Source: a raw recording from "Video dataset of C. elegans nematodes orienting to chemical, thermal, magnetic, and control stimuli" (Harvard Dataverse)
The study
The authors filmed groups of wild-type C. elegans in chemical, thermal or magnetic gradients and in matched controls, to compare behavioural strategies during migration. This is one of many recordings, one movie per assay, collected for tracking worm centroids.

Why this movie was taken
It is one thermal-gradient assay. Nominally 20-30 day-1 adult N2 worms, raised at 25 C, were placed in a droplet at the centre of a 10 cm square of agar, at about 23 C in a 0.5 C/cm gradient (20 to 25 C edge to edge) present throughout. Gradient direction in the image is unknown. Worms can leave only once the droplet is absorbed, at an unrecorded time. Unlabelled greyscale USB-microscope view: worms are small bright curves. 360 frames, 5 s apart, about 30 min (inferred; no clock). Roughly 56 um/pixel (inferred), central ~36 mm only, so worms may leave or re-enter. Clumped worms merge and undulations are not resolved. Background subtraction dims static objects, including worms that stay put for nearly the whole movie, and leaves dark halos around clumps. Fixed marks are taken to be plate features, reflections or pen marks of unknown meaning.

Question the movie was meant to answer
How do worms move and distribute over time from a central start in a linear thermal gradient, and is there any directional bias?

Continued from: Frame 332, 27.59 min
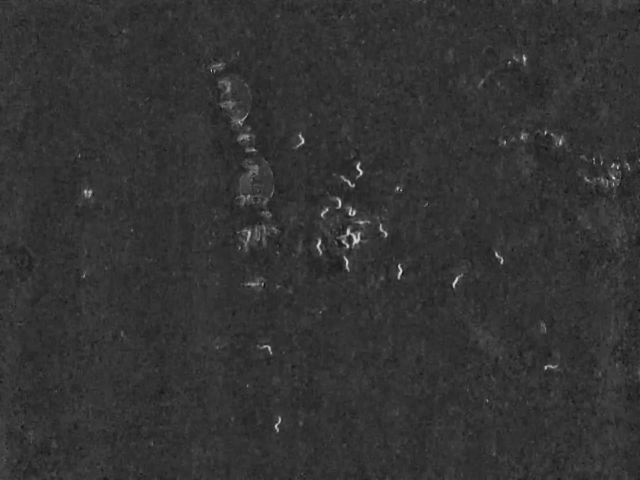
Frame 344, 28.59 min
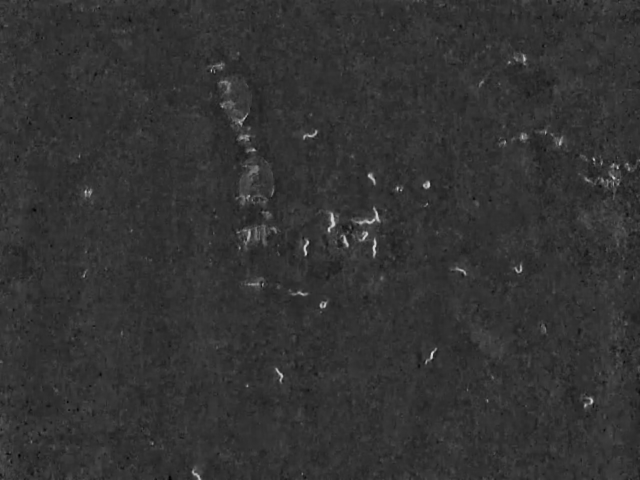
The starting clump has now essentially dissolved into single crawlers, so turning, rather than liquid, mainly limits dispersal. The last knot opens into a short chain by 27.75 min, which parts by about 28.25 min; by 28.59 min worms surround a nearly empty centre, with only pairwise contacts. Two worms meet above the core and two below it, and both pairs separate within about 20 s, so contact no longer traps them. The thin, unmoving worm beside the core seems to change shape, but another worm probably lies over it.

One worm crawls nearly 11 mm in 60 s (roughly 180 µm/s) in a closed loop on the right, and so ends under 1 mm from where it began. Another runs about 4 mm on the upper right, gaining about 2 mm outward, then curls into a tight ring, probably an omega turn. A third makes a sustained run of about 5 mm downward. A worm leaves at the bottom edge and one, possibly the same, reappears about 10-20 s later farther left, arcs up into view and heads down and left again. Outliers still favour the right and below, but looping and mixed headings leave thermal bias unproven.

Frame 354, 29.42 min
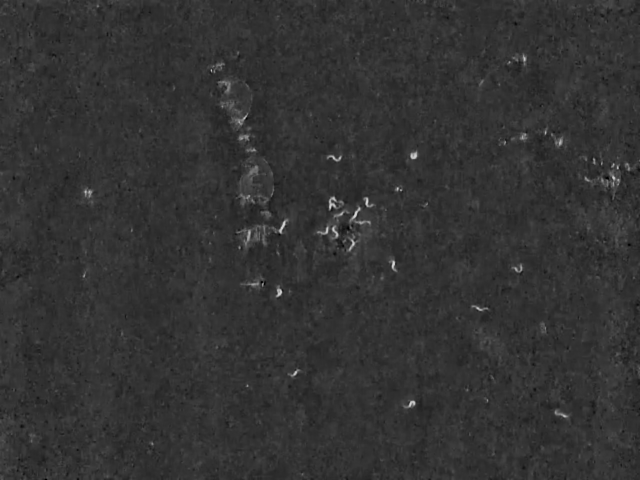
Search near the start now pulls some worms back together. The worm coiled below the start opens, consistent with finishing an omega turn, and crawls about 2.7 mm up into the group in 25 s (roughly 110 µm/s). Another returns from above. The bodies chain and touch around the old centre, but by 29.42 min eight or nine, mostly separable, lie within about 2 mm. Chance re-entry and brief contact explain this better than renewed capillary packing, though lingering moisture or a local cue could contribute. One worm leaves toward the lower right at a similar pace.

Farther out, runs keep ending in turns. A lower worm crawls nearly 4 mm downward in 25 s, then comes back about 1 mm and curls. Another runs rightward about 2 mm, turns back, then heads downward, while its far-right neighbour bends almost in place. The bottom-edge worm disappears, probably leaving view. Right and lower outliers therefore persist without sustained outward progress, which further weakens the case for thermal bias.

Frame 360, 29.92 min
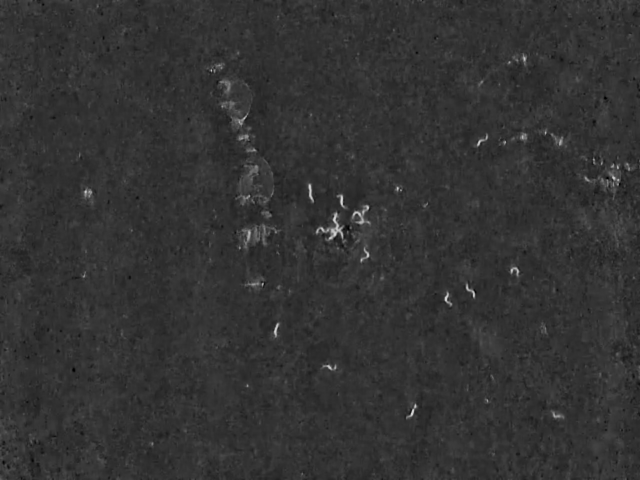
At the close, the worms are still searching in runs and turns, with contacts forming and breaking near the start and little net spread farther out. Several bodies knot tightly above the old centre at about 29.59 min, then separate by 29.84 min. Others cross in a star by 29.92 min, while one worm crawls off below. Holds this brief fit collisions better than capillary trapping. A worm from above crawls back to the group's edge. Another on the left coils, then curves upward past the group about 3 mm out without joining it.

On the upper right, a tightly curled worm opens and runs nearly 4 mm outward in 30 s (roughly 125 µm/s), consistent with leaving an omega turn. Another runs about 3.5 mm down and right. Two more loop back to about 1 mm or less from where they began, and the far-right worm bends in place.

The eight worms beyond about 6 mm lie mainly to the right or below. With mixed headings, unseen leavers and unknown gradient direction, that asymmetry suggests a bias but does not demonstrate thermotaxis. A worm group without a thermal gradient can end up just as one-sided by chance.

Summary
Crawling worms explore by alternating runs with sharp turns. In other work, AFD neurons sense temperature changes and act through interneurons to bias those turns. Here, physical release came first. Two worms were already free at 0.00 min, but most were packed together, probably held by leftover liquid. The clump loosened unevenly from about 7.5-11 min, shed several worms around 12.5 min, then tightened again. Free worms could crawl at about 100-200 µm/s, but curling, pivoting and doubling back kept most within about 6 mm. Curled postures that opened onto new headings fit omega turns, although heads and tails could not be told apart. A 5 mm run at 13.1-13.6 min only curved around the clump; from about 17 min a few worms made outward runs of 4-7 mm, often followed by turns inward. The core broke into chains from about 24 min and mostly separate worms by 27.6-28.6 min. One worm that emerged from the clump at about 5-6 min hardly moved and never left. Some others returned and touched again. At 29.92 min roughly half the visible worms remained near the start, while others were about 7-15 mm away.

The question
The movie answers the question partly. It shows the movement clearly: delayed, staggered release, then brisk runs largely cancelled by turns, so spread is modest (0.00, 12.58, 20.84 and 29.92 min). It does not establish thermotaxis. Early free worms lay on several sides, and distant worms lay both above and below at 20.84 min. By 29.92 min eight worms were beyond about 6 mm, mostly to the right or below and few to the left. The left has slightly more visible room, so framing alone does not explain this. However, two no-stimulus controls (LINCTRL_1 and LINCTRL_8) released their worms with a similar or longer delay and ended with a similar share near the start, and in LINCTRL_1 the distant worms lay just as strongly to one side with no gradient at all. The worms are few, several left view unseen, headings were mixed, and gradient direction is unknown. Most stayed where temperature differed by only a few tenths of a degree.

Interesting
1. Release was reversible: the mass loosened, retightened and re-formed as chains. Because release is also delayed without a gradient, the hold is probably not thermal. Capillary hold is likely (moderate confidence), with aggregation or a local cue as alternatives. Recording droplet absorption, varying droplet volume, and comparing N2 with *npr-1* mutants, which aggregate more, would help separate these.

2. Worms crawled back toward the start even when free, as at about 1.2 and 7.0 min and again at 28.6-29.4 min after the clump had dispersed. Residual moisture, food traces or worm-derived chemicals could attract them, but random turning could suffice (low confidence in attraction). Returns could be compared with a simulated random walk and with plates given worm-free droplet fluid.

3. Long outward runs were mostly late, while many recently released worms still turned close to the start. In other work reorientation rates fall over tens of minutes off food, with an abrupt switch in only about half of worms (PMC12310198). The change here might instead follow time since release (low confidence, since identities are often lost and one 5 mm run came early). Tracking marked worms released at known times after food removal, with turn rates measured on gradient and uniform plates, would test this.

